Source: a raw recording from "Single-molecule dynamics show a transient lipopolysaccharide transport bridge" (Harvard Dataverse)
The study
The authors label one subunit of the machine (LptA, B, C, D or E) with a dye and film single molecules in bacteria, inferred to be live Escherichia coli. By general knowledge, these proteins carry LPS from the inner to the outer membrane. Fast recordings (0.1 s per frame) are for tracking; slower ones (0.5-1.3 s per frame) are for spot lifetimes.

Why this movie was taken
It is one of many lifetime recordings, here of untreated cells with no stimulus. Grey is labelled LptC, the inner-membrane-anchored subunit; tag and exact dye are unknown. TIRF lights only the cell side next to the coverslip. Cell outlines are not shown. The 150 frames, 0.50 s apart (0-74.8 s), start a 400-frame, 200 s recording. The field is a spot-rich 30.7 µm square crop, 0.080 µm per pixel, smoothed, background-subtracted, at fixed contrast, without bleach or drift correction. Spots are diffraction-limited and can also vanish by bleaching, blinking or leaving the lit zone; some may be dye on the glass. Brightness and spot counts cannot be compared between movies.

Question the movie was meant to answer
How long do individual LptC spots remain visible, and how do they behave while they do?

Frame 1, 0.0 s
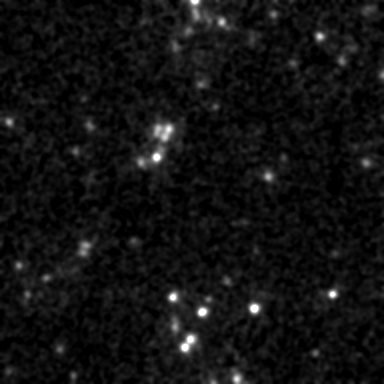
Gram-negative bacteria build LPS at the inner membrane and must deliver it to the cell surface. From other work, the ATPase LptB, with LptF and LptG, pulls LPS out of the inner membrane and passes it to LptC, whose single helix anchors it there while its periplasmic domain receives the lipid. LptA then bridges the periplasm to LptD and LptE in the outer membrane. An LptC locked into a bridge should be held nearly still by its outer-membrane partner, whereas an unbridged one should diffuse along the inner membrane. The recording asks how long such states might last in untreated cells, with bleaching and blinking also ending spots.

At the start, labelled LptC is sparse enough to appear as separate spots, many compact and round, which fits molecules that barely moved during the exposure. Freely diffusing LptC would probably smear into the faint haze, so slow imaging favours confined molecules. In the close-up, several spots crowd within about 1 µm, with two more roughly 2 µm away; this group could fit on one E. coli cell, though no outline confirms it. Brighter spots may hold more than one dye or lie nearer the glass, and isolated ones may be stuck dye. One frame cannot show binding or lifetime.

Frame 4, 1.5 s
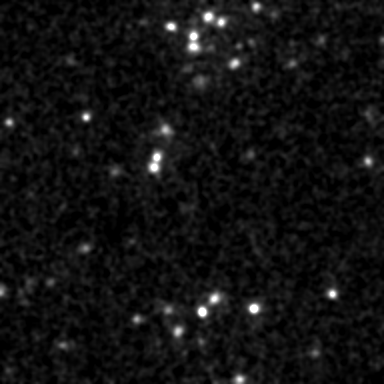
Labelled LptC seems to be in at least two motion states: some molecules are held for at least 1.5 s while others move on within half a second. Held spots, including the two brightest steady ones low in the field and the brightest in the crowded group, keep their places in every frame. Bridges to the outer membrane could hold them this way, but dye stuck to the glass would look the same. Close by, one spot appears to creep about 1 µm over 1.5 s and others rearrange; because their neighbours stay put, this is not stage drift but probably LptC moving in the inner membrane.

Beside the steady spot in the crowded group, a second appears by 0.5 s and remains within a few tenths of a micron: a possible capture, or diffusion into the lit zone. Another spot holds still through 1.0 s, then is nearly gone, by release, bleaching or blinking. The earlier note read too much into compact shape: some compact spots moved or vanished within a frame or two, so persistence is the better test of confinement.

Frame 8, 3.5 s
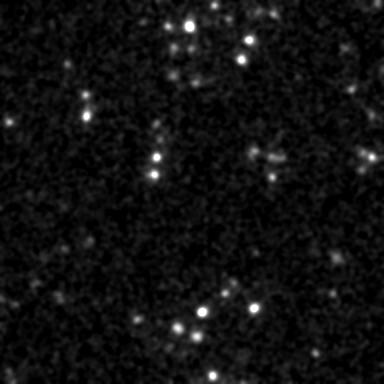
Individual LptC molecules seem to alternate between brief holding and movement, while others stay put much longer. In the tight pair near the middle of the field, one molecule has not shifted, but its close neighbour is gone from its place by 2.0 s. Streaks and spots then come and go on both sides, until a compact spot sits about 1.4 µm away at 3.5 s. They keep to a strip roughly 4 µm long, as LptC confined to one cell's inner membrane probably would, so the steady spot may be a bridged LptC amid unbridged ones. Any capture of the neighbour was short.

Elsewhere, an LptC visible in place at 2.5 and 3.0 s gives way to a bar about 1 µm long, probably release followed by diffusion within one exposure. Another bright spot, low on the far side, disappears by 2.0 s, yet a dim one lies there at 3.5 s: blinking fits, so disappearance need not mean release. The two brightest steady spots persist, bridged or stuck to glass.

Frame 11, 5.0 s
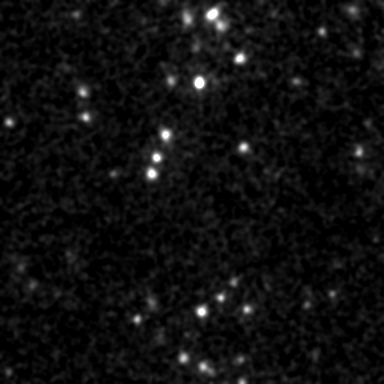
Labelled LptC keeps switching between wandering and holding. The clearest candidate capture is in the upper half: a faint, tailed spot at 3.5 s becomes compact and bright at the same place by 4.0 s and stays there at 4.5 s. That is what a diffusing LptC joining a bridge could look like, though a dye recovering from a dark state could mimic it. By 5.0 s the spot is brighter and about 0.25 µm away, so a second molecule may overlap it.

Next to the unmoving molecule mid-field, its neighbour blurs and sharpens again within about 0.3 µm, probably confined but not rigidly held. Above them, a smear fades and a compact spot then lies there at 5.0 s, too new to call bound.

Low in the field, one bright LptC holds its place while another, about 4 µm away, shifts roughly 0.6 µm and dims. If this is the same molecule, it is not dye fixed to glass, and long-lasting LptC spots need not be rigidly anchored.

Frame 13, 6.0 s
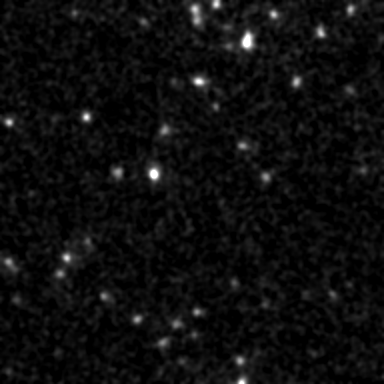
LptC's stable spots are proving provisional: molecules held for seconds can still loosen or vanish. Low in the field, the bright LptC held since the start abruptly dims by 5.5 s, and a weaker spot lies about 0.4 µm away, where it stays at 6.0 s. One molecule slipping would argue against glass-stuck dye, but bleaching beside a second molecule would look the same. Several neighbours disappear together while others nearby hold, so bleaching, release or a cell tilting from the lit zone are all possible.

Mid-field, the lowest LptC stays put while the one above fades and is gone by 6.0 s. The new spot above them holds through 5.5 s, then blurs and shifts about 0.3 µm, a brief hold at most.

Near the top, a compact spot becomes a faint streak, then a bright spot about 1.5 µm from its start, possibly release, diffusion and recapture. Below it, the brightest LptC keeps its place but dims, consistent with continued anchoring while one of two overlapping dyes is lost.

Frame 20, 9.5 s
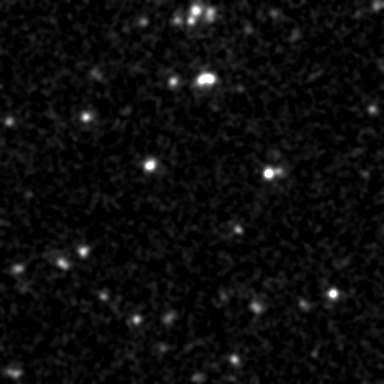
LptC holds on for seconds in some places and rearranges continually in others. Toward one flank, an LptC that was dim at 6.0 s brightens at 7.0 s, nearly darkens at 7.5 s and is at full strength in one place from 8.0 to 9.5 s. The same site, to within about 0.1 µm, was just as bright from 0 to 1.5 s, so a blinking molecule that stayed anchored, or stuck dye, is likelier than a new capture. Mid-field, another LptC stays within about 0.4 µm, brightens by 8.0 s and elongates at 8.5 s; by 9.5 s a fainter neighbour is resolved 0.8 µm away. Probably a mobile LptC passed beside a held one.

By contrast, the bright LptC across from it is replaced by a smear at 6.5 s, three spots by 7.0 s and finally one spot 0.8 µm away. This looks like several molecules diffusing in one membrane, not one long hold.

In the upper half, one site is lit at 6.5 s, empty at 7.0 s and lit again at 9.5 s, through blinking or repeat visits. About 2.7 µm away, LptC stays from 7.0 s and becomes two-lobed, supporting overlapping molecules. The brightest LptC near the top is gone, by bleaching or release.

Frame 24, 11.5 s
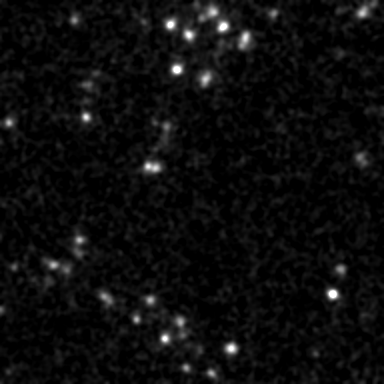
LptC divides between durable holds and short stops along the inner membrane. The clearest hold is the LptC toward one flank, at steady brightness and unchanged in place from 8.0 to 11.5 s. Because that site was equally bright in the first 1.5 s, this is better read as one fixed molecule or stuck dye that went dim and recovered than as a capture. At the top of the field, one LptC settles by 10.0 s and stays through 11.5 s while its neighbours rearrange every frame, a new candidate capture.

Mid-field, one bright LptC resolves into two spots about 0.6 µm apart by 10.0 s. Another pair appears about 3 µm above it by 10.5 s, with a faint trail between, and fades to a streak by 11.5 s. These molecules probably share one cell's membrane, the trail being LptC that moves during the exposure.

Across from it, the held LptC and its neighbour merge at 10.0 s, dim, and are gone by 11.0 s, through bleaching, release or leaving the lit zone. In the upper half, the two-lobed spot loses one lobe by 10.0 s while the other stays within about 0.3 µm, which supports separate molecules.

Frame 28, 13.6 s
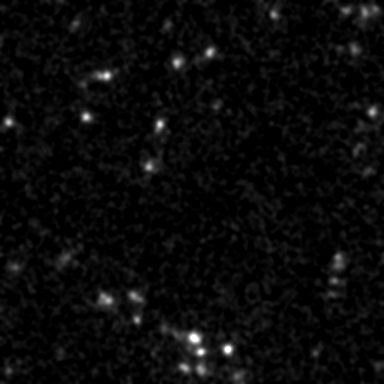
Several LptC holds end in this interval, and none can be assigned cleanly to release or bleaching. On the far flank low in the field, a bright LptC keeps its place through 13.1 s, but at 13.6 s a broken streak about 3 µm long runs through that site. The molecule may have broken free and diffused along its cell within one exposure, but the streak's separate pieces also fit several other LptC moving past a dye that had just gone dark. The hold at the top of the field lasts through 13.1 s, about 3 s in all, then nearly vanishes with no such trace.

New stops also form. In the upper half, a smear at 12.0 s gives way to a compact spot that stays from 12.6 to 13.6 s, consistent with capture. Across from mid-field, the LptC lost at 11.0 s is relit at 12.0 s within about 0.3 µm and as bright as before, then dark again by 13.1 s, so blinking or a second molecule ended and restarted that spot. Mid-field, one of the paired LptC spots is lost by 12.0 s; the other shifts nearly 1 µm by 13.1 s, then a spot lies at the old place, through return or exchange of molecules. Other spots stay put, one dimming and recovering, so dimming alone is poor evidence of release.

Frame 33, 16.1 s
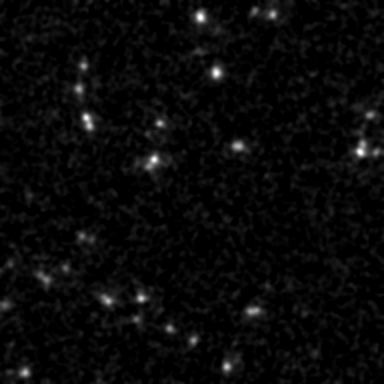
LptC keeps exchanging between held and moving states, and several sites now carry more than one molecule. In the upper half, one LptC stays put for the whole 2.5 s until another lies about 0.8 µm away at 16.1 s. Across from it, another holds but dims, while just below, two bright lobes separate by over 1 µm at 14.6 s, bend into a bar and blur: probably several mobile LptC beside a held one. Above them, a bright spot appears at 15.1 s and stays put, through capture, unblinking or arrival in the lit zone.

Low in the field, a spot appearing at 14.1 s holds for about 1 s, then dims, shifts and broadens within 0.4 µm, suggesting loosening more than simple bleaching. Its bright neighbour fades over successive frames, perhaps losing several dyes.

On the far flank, the streak breaks into three spots at 14.1 s before fading, so several LptC molecules probably made it rather than one released from its hold.

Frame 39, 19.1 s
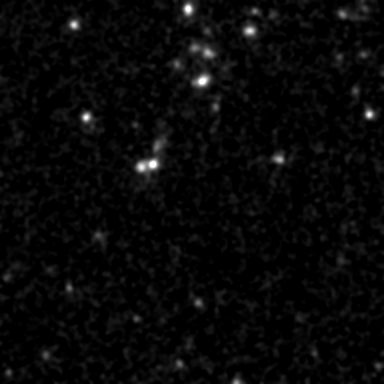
LptC is doing both things at once inside what are probably single cells: a molecule stays anchored while others pass it. Along one flank, one LptC keeps its place from 16.6 to 19.1 s while neighbours appear, shift and vanish within a strip about 4 µm long. Across the field, the upper half of a pair also holds for 3 s while its partner, about 0.7 µm away, fades. A bridged LptC beside unbridged ones fits both cases.

Near the top, an LptC appears faintly at 17.1 s, sharpens by 17.6 s and stays, a new capture candidate.

Holds also end. In the upper half, a bright LptC is lost by 17.1 s. Another brightens, holds to 18.1 s, dims and vanishes; the spot then seen 3.4 µm away need not be that molecule, because its site was also lit at 16.6 s.

The crowded pair mid-field trades brightness between two spots 1 µm apart, through blinking or exchange of molecules.

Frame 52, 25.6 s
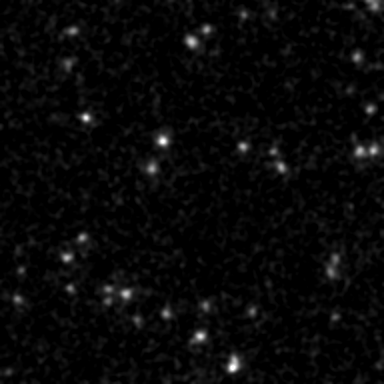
LptC's longest holds continue while mobile copies re-form and scatter around them. Across from the mid-field pair, a bright LptC keeps its place in every view for the full 6.5 s, as does a dimmer one low on that flank; a bridge or glass-stuck dye fits both. Another low spot stays put through 23.6 s, brightens slightly off its site at 24.6 s, and lies about 0.6 µm away by 25.6 s. If it is one molecule, it has loosened and was not stuck dye, though a second LptC may have replaced it.

The mid-field pair shifts its bright positions by up to about 1 µm by 22.1 s, becomes streaks, then resolves into spots 2.4 µm apart. That weakens my earlier picture of brightness traded between two sites and favours several mobile LptC in one membrane.

In the upper half, one site is bright through 22.1 s apart from a dip at 20.1 s, empty at 23.6 s, lit at 24.6 s and empty again: repeat visits or blinking, so a single disappearance cannot set a binding lifetime.

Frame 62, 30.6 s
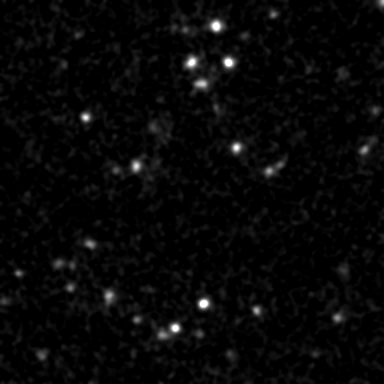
LptC holds and releases within the same membranes, and some sites are reoccupied. In the upper half, one cluster has three bright LptC spots at 27.1 s and only smears at 28.1 s. By 29.1 s three spots are back, one near its old place, blurred at 29.6 s and compact again at 30.6 s. Blinking alone would hardly darken all three together; probably several mobile copies diffused, or that part of the cell tilted from the lit zone. Mid-field, a site lit at 25.6 s is empty at 26.6 and 27.1 s, then occupied through 30.6 s within about 0.5 µm, by return or exchange.

Above these, an LptC absent at 28.1 s appears by 29.1 s and stays put for 1.5 s, a new capture candidate.

Low in the field, one LptC keeps its place for the full 5 s but brightens sharply by 29.1 s, through a second molecule arriving or movement nearer the glass. Of a nearby pair seen together from 26.6 s, one disappears after 28.1 s while the other dims but remains. Along the upper flank, one LptC stays fixed throughout, bridged or stuck to glass.

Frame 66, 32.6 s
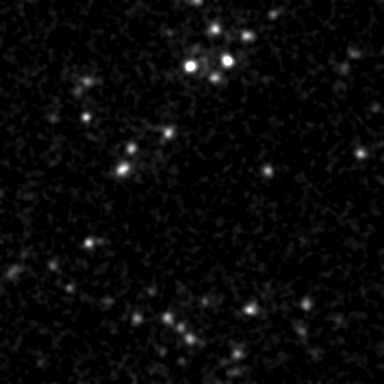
LptC shows holding, creeping and roaming at once. In the upper half, two bright molecules about 3 µm apart stay within about 0.3 µm while a third, between them, dims and then a bright spot sits 1.2 µm from its place at 31.6 s, probably an unbridged LptC.

Mid-field, one LptC creeps about 1.1 µm in small steps over 2 s, too far for a fixed bridge or glass-stuck dye, if it is one molecule. Above it, others sharpen out of haze by 32.6 s.

Beside the fixed LptC along the upper flank, a string of spots turns into a short bar by 31.6 s, consistent with mobile copies in the same cell.

Low in the field, the LptC that had brightened at 29.1 s dims and nearly vanishes at its site, favouring bleaching but not excluding release. Another LptC, on the far flank, settles by 31.6 s and holds for 1 s: a possible capture. A site near the top nearly goes dark at 31.6 s and is relit at 32.1 s, by blinking or exchange.

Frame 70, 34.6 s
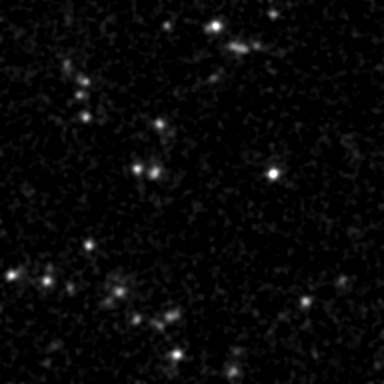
LptC holds end in two ways here, one abrupt and one gradual. In the upper half, one of the two bright molecules that had stayed about 3 µm apart keeps its place through 33.1 s, then is gone by 33.6 s, so bleaching and release are equally possible. The other creeps about 0.5 µm, dims by 34.1 s, and a bar over 1 µm long lies beside its last position at 34.6 s. Its neighbour meanwhile moves about 1 µm toward it, so both probably became mobile; the earlier tight hold was not a permanent anchor or glass-stuck dye, if it is one molecule.

Mid-field, LptC spreads into faint haze by 33.6 s and compact spots return by 34.6 s, fitting diffusion between brief stops. Across from it, a steady LptC brightens, then shifts about 0.4 µm, perhaps as a second molecule arrives.

Low on the near flank, a smear becomes a compact spot by 33.1 s and holds for 1.5 s, a new capture candidate. The fixed LptC on the upper flank persists.

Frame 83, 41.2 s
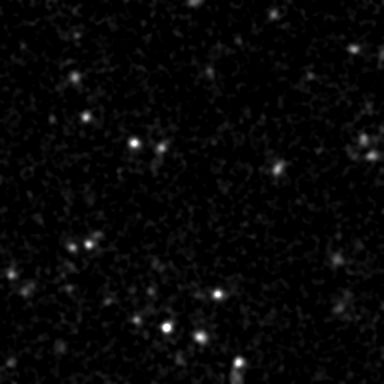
LptC holds end in some places while bright copies elsewhere stay fixed, so brightness does not tell which will come loose. On the near side, three bright LptC spots outlast the whole 6.5 s: the one on the upper flank, one lower on that flank that dips at 36.1 s and recovers, and the one captured near the edge at 33.1 s. All stay within about 0.2 µm, fitting bridges or stuck dye.

Across from mid-field, the bright LptC holds near its place to 35.6 s, dims and is absent from 36.6 to 38.7 s. A bright spot nearly 2 µm away at 39.2 s lies in a second strip of moving LptC that meets the first at an angle; by 40.7 s a spot is back in the first strip, elongated at 41.2 s. The strips are probably two neighbouring cells, so different molecules are likelier than one leaving and returning.

The mid-field LptC cluster also nearly empties by 36.6 s and refills by 38.2 s, probably by diffusion or brief exit from the lit zone. One copy there then holds from 40.2 to 41.2 s.

Near the top, a very bright LptC spot stays put from 37.1 to 40.7 s and is dark at 41.2 s, but one dark frame cannot separate departure from blinking.

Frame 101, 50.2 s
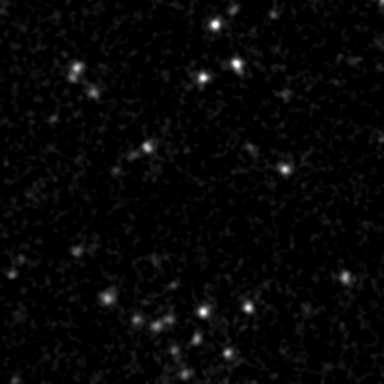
LptC's clearest long holds end here, each within one frame. The bright LptC on the upper flank, in place since 0.5 s at nearly steady brightness, is still lit at 44.2 s and gone at 44.7 s, about 44 s in all. Lower on that flank, a bright one held since about 31 s is lost between 46.7 and 47.2 s, and a dim one held since 17.6 s between 42.7 and 43.2 s. Single-step loss suggests one dye each, but bleaching and release would look alike. Another LptC appears 1.7 µm from the upper site while it is still lit, so that one is not the released molecule.

Mid-field, one bright LptC stays near its place to 44.7 s; only haze remains at 45.7 s, then a compact spot forms about 3 µm away by 46.7 s, holds to 48.7 s and shifts about 1 µm by 50.2 s. The two places lie in separate strips of moving LptC that meet at an angle, so different molecules, probably in neighbouring cells, are likelier than one diffusing between stops.

Low in the field, most bright spots vanish at 48.7 s and several return by 50.2 s. A dim fixed spot nearby keeps its strength, so neither focus loss nor bleaching explains it all. In the upper half, two LptC 1.7 µm apart are held together from 45.2 to 47.2 s. The near-edge spot stays in place but flickers.

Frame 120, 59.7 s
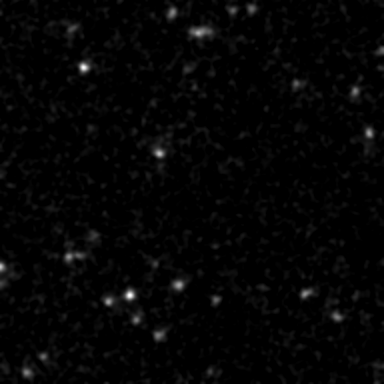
LptC splits further into a few immobile copies and many that pause only for seconds. Low in the field, one dim LptC stays in place for all 9.5 s apart from a single dark frame at 54.2 s, which shows that a fixed spot can blink. Moving LptC has kept nearly 1 µm away from it, so dye stuck to glass is likelier than a bridge. About 2.7 µm away, another LptC, within a strip where others move, keeps its position unbroken from 52.7 to 59.7 s, a better bridge candidate.

The near-edge LptC, held since 33.1 s, is lost between 54.7 and 55.2 s after about 22 s, by release, bleaching or exchange; other spots then shift around its place and two straddle it by 58.2 s. That ending does not argue against a bridge.

In the upper half, one site is lit within about 0.4 µm from 51.7 to 55.2 s but dims at 52.2 and 54.2 s, elongates, and is gone by 56.7 s, through blinking, exchange or several molecules. Across from mid-field, a site is empty at 53.2 s, relit nearby at 55.2 s, two-lobed at 56.7 s, and empty again by 59.7 s. The two lobes favour several mobile copies over one blinking molecule.

Mid-field LptC rearranges over 3 µm, fades to haze at 58.2 s, then re-forms a spot, probably diffusion with brief stops.

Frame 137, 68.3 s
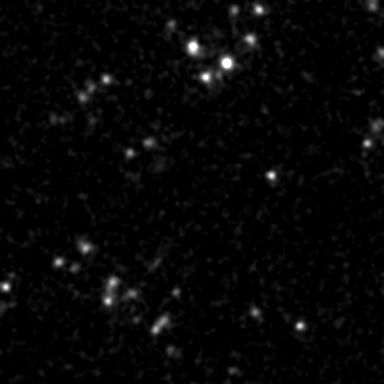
LptC's two durable low sites outlast this interval, but not as unbroken holds. The dim, fixed spot away from the moving LptC falls to about half strength at 65.8 s and stays so, as if one of two dyes bleached. Its neighbour 2.7 µm away, inside a strip of moving LptC, is lit without a break from 52.7 to 66.8 s, about 14 s, then dark at 67.3 and 67.8 s and relit at the same place at 68.3 s. Blinking or a second LptC reaching the same partner could both do this. Other spots in that low group are no fainter as a whole, so neither a focus change nor a cell leaving the lit zone is needed.

Near the top, LptC changes from a bar to four spots by 61.2 s, then rearranges within several microns. One site there is bright at 61.2 s, empty at 62.8 s, lit from 64.3 to 66.8 s, then replaced by a spot about 0.6 µm away. Return, exchange of molecules or blinking could explain it; a site favoured for capture is only a guess.

Mid-field LptC becomes two compact spots by 62.8 s, nearly disappears at 64.3 s, then re-forms one spot and later two, favouring brief stops over bleaching.

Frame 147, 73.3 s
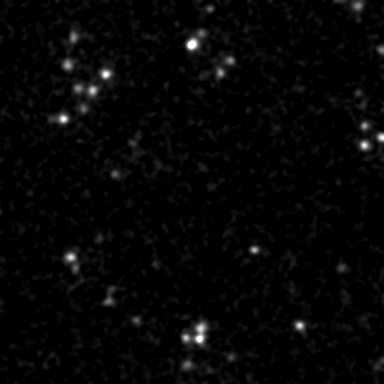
LptC keeps a few lasting holds while mobile copies regroup around them. Low in the field, the LptC relit at 68.3 s moves about 0.3 µm at 69.3 s and is back by 70.8 s, then dims by 73.3 s. That excursion does not fit dye fixed to glass; a loosely held molecule, or two taking turns, is likelier. Its dim neighbour and another low LptC, farther out, do not shift, so bridges or stuck dye remain possible there.

Near the top, two LptC spots about 1.2 µm apart dim at 69.8 s and recover at 70.3 s, while a neighbour stays bright; that neighbour then nearly goes dark for one frame at 70.8 s while the pair stays lit. A common focus shift cannot explain these opposite changes; brief excursions, exchange or blinking could.

Across from mid-field, one site is bright at 69.8 s, dark at 70.8 s, relit at 71.8 s and dark again by 73.3 s. About 6 µm below it, a spot appears at 71.3 s, brightens and holds to 73.3 s, but no moving LptC has been seen around it, so it is probably dye landing on the glass rather than a capture. In the upper half, a faint group refills to several compact spots, so its earlier dimming was not all bleaching.

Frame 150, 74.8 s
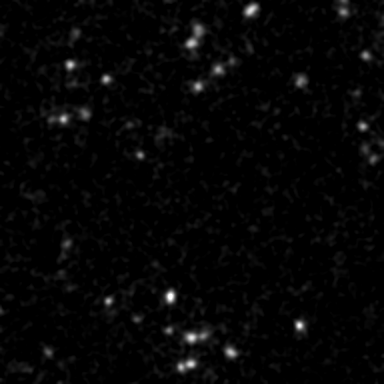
LptC ends this stretch as it has behaved throughout: a few copies stay held while most stop only briefly. The LptC low in the field that faded at 73.3 s is sharp again at the same place, so that fading did not mark release. The site has been occupied for most of the last 22 s, but with a dark gap of 1 s and a 0.3 µm excursion, so one rigid hold by one molecule is not shown; repeat visits or a blinking, loosely held LptC fit equally well.

Two bright copies arrive in a single step: one near the top by 73.8 s, staying within about 0.3 µm for 1 s, and one low in the field, fixed from 74.3 to 74.8 s. Capture, unblinking or entry into the lit zone could explain both.

On the near flank, a bright LptC splits, smears and fades over 1.5 s while the signal shifts about 1 µm, favouring loosening over one-step bleaching. The low cluster goes from three spots to one, then separates again, probably mobile copies meeting within a membrane.

With only 75 s seen and no bleaching correction, these visible times are not binding lifetimes.

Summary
In Gram-negative bacteria, inner-membrane-anchored LptC receives LPS from LptB, F and G and passes it to LptA, which bridges to LptD and LptE in the outer membrane [PMC7237710]. Bridged LptC should be nearly still and unbridged LptC should diffuse. That scheme comes from other work; the movie shows only LptC.

LptC kept the same mix of behaviour throughout, while visible spots fell from about 43 to 27 per frame by 60-67 s, then rose slightly, probably mostly bleaching. Moving LptC filled rod-shaped strips up to about 4 µm long, probably cells; in a companion movie with cell images, such strips mostly followed the cells. Inside the strips most spots lasted a frame or two and about one in ten held for 1 s or more. The longest steady bright spot, on the upper flank at the end of one strip, stayed put from 0.5 to 44.2 s and vanished in one step. A far-flank site, bright at 0-1.5 s and 8.0-13.1 s but dim and flickering between, shows that a spot can go dark without moving. Mid-field LptC repeatedly faded to haze and re-formed, though at 45.7-47.2 s in a different strip, so not as one molecule.

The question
The movie answers the behaviour part partly and the duration part only roughly. Of about 2,400 unbroken runs inside the strips, 251 lasted at least 1 s, against about 30 when the frames are shuffled, so short holds are real; only 7 lasted over 5 s. While visible, spots stayed fixed, jittered within about 0.3 µm, crept about 1 µm (30.6-32.6 s), smeared or merged. Jitter need not mean a bridge: in other work the inner-membrane protein TonB stays within about 0.27 µm while free to move inside that area [PMC5147803].

These are not binding lifetimes. Blinking, bleaching and overlap also end or extend spots, and nothing here marks a bridge. Bleaching correction and a cell outline are needed.

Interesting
First, long-lasting spots are concentrated outside the strips: 13 of 234 runs there exceed 5 s, against 7 of about 2,400 inside. The most durable, low in the field from 1.5 to 74.8 s with blinks, lies 0.9 µm from the nearest strip. Many of the longest are therefore probably dye on glass (fairly sure). Test: cell outlines and cell-free dye controls.

Second, a few long holds do sit in or at the edge of strips: about 44 s on the upper flank, about 15 s below it (31-46.7 s), about 22 s with flicker at the near edge (33.1-54.7 s) and 14 s low in the field (52.7-66.8 s). These are the better bridge candidates; low to moderate confidence. Test: LptD or LptA depletion, and two-colour imaging with LptD.

Third, some sites go dark and relight, as in the upper half at 20.1-25.6 s and low in the field at 66.8-68.3 s, and several copies sometimes vanish and return together (27.1-29.1 and 48.7-50.2 s) while fixed spots keep their brightness, so focus is not the cause. LptC may return to fixed partners, blink, diffuse together or ride a rocking cell. The changes are clear, the cause is not. Test: blinking measured in fixed cells, and a second membrane marker.

